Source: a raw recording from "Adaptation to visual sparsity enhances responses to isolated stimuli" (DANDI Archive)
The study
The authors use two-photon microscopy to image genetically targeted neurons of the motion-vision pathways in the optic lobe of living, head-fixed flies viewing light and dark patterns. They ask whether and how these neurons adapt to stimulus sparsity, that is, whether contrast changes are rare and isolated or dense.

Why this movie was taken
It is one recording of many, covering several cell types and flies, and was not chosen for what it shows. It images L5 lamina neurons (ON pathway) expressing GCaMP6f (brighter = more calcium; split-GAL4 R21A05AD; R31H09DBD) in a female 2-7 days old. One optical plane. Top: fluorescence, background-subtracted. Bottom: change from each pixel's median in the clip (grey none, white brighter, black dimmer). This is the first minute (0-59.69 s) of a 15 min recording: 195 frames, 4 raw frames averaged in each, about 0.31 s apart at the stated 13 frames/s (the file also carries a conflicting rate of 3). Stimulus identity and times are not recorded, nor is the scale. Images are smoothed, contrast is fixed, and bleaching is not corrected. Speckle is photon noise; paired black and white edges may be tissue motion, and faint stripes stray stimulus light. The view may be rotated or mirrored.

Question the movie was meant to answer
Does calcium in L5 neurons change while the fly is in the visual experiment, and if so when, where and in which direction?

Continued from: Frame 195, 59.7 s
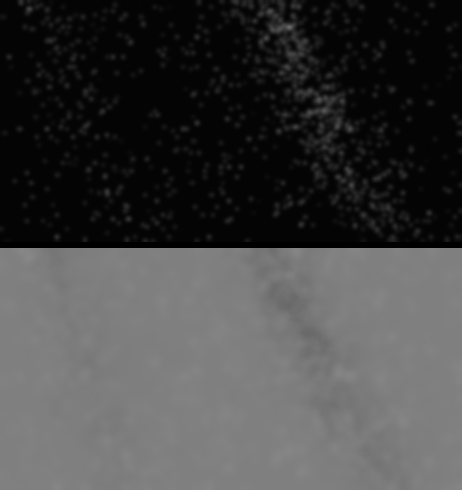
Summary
L5 neurons carry ON signals from the lamina to the medulla, one cell per column. From other work, light makes L1 release less inhibitory glutamate, so L5 depolarises and takes up calcium.

From 4.0 to 16.3 s, GCaMP6f signal peaked seven times, about 2 s apart, nearly together across columns and without decline. Rises accompanied or slightly followed background speckle, the probable sign of a bright display. Calcium usually began falling while speckle stayed high, then dipped below median once it dropped, probably as L1 inhibition returned.

The rhythm had stopped by 18.2 s. Low periods (about 18-23, 30-36, 41.5-45, 50.5-52 and 57.5-59.7 s; the second is shallower) then alternated with strong responses near 27.4-27.7, 38.5-38.8, 47.1-47.4 and 55.4-55.7 s, some with a clear smaller rise first (25.8, 45.8, 54.5 s). Each swept along the columns in about 0.4 s. The fainter second layer, probably L5's other medulla arbor, led the main band near 27 s, trailed it near 39 s and kept step near 47 and 55 s. No response weakened progressively.

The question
Largely answered. L5 calcium clearly changes, in both directions: it rises above median along both layers (10.2 s; 47.4 s) and falls below it (20-23 and 59.7 s). Repeated rise and decay in place, with an unchanged floor, argues against bleaching, and clumped, lagging signal argues against leaked light alone.

Stimulus identity and times are missing, but two other flies' first-minute recordings (L5 and Tm3) show the seven pulses and later responses at nearly the same times, so a shared visual stimulus drives them. The other L5 fly also repeats the sweep directions and the second layer's lead and lag, which makes focus shifts an unlikely cause. Below median means low relative to this clip, not proven inhibition below rest. Adaptation to sparsity cannot be judged.

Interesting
1. L5 calcium often falls while the display still seems bright (8.3, 10.5, 16.6, 28.3-28.6 s). L5 may signal brightening more than sustained light, through L1 relaxation or inhibitory feedback from C2 and C3, which contact L5 (PMC13211874). Fairly sure of the fall, unsure of the cause. Test: long light steps with recorded timing, imaging L1 calcium and glutamate at L5, then silencing C2 and C3.

2. Activity sweeps across columns in opposite directions (lower first near 38.5 and 47 s; upper first near 27.4 and 55.4 s), and the second layer's lead becomes a lag. This probably reflects features moving in different directions over columns that the plane cuts at different places. Fairly sure. Test: map each column's receptive field in both layers and present edges moving in four directions.

3. The late responses match or exceed those in the 2 s rhythm, although far less light leaks in (27.4, 38.5, 47.4 s). Local contrast may drive L5 better than a full bright field, or L5 may regain sensitivity during quiet. Low confidence in either. Test: identical local and full-field flashes after varied quiet intervals, with a calcium-insensitive reference fluorophore.

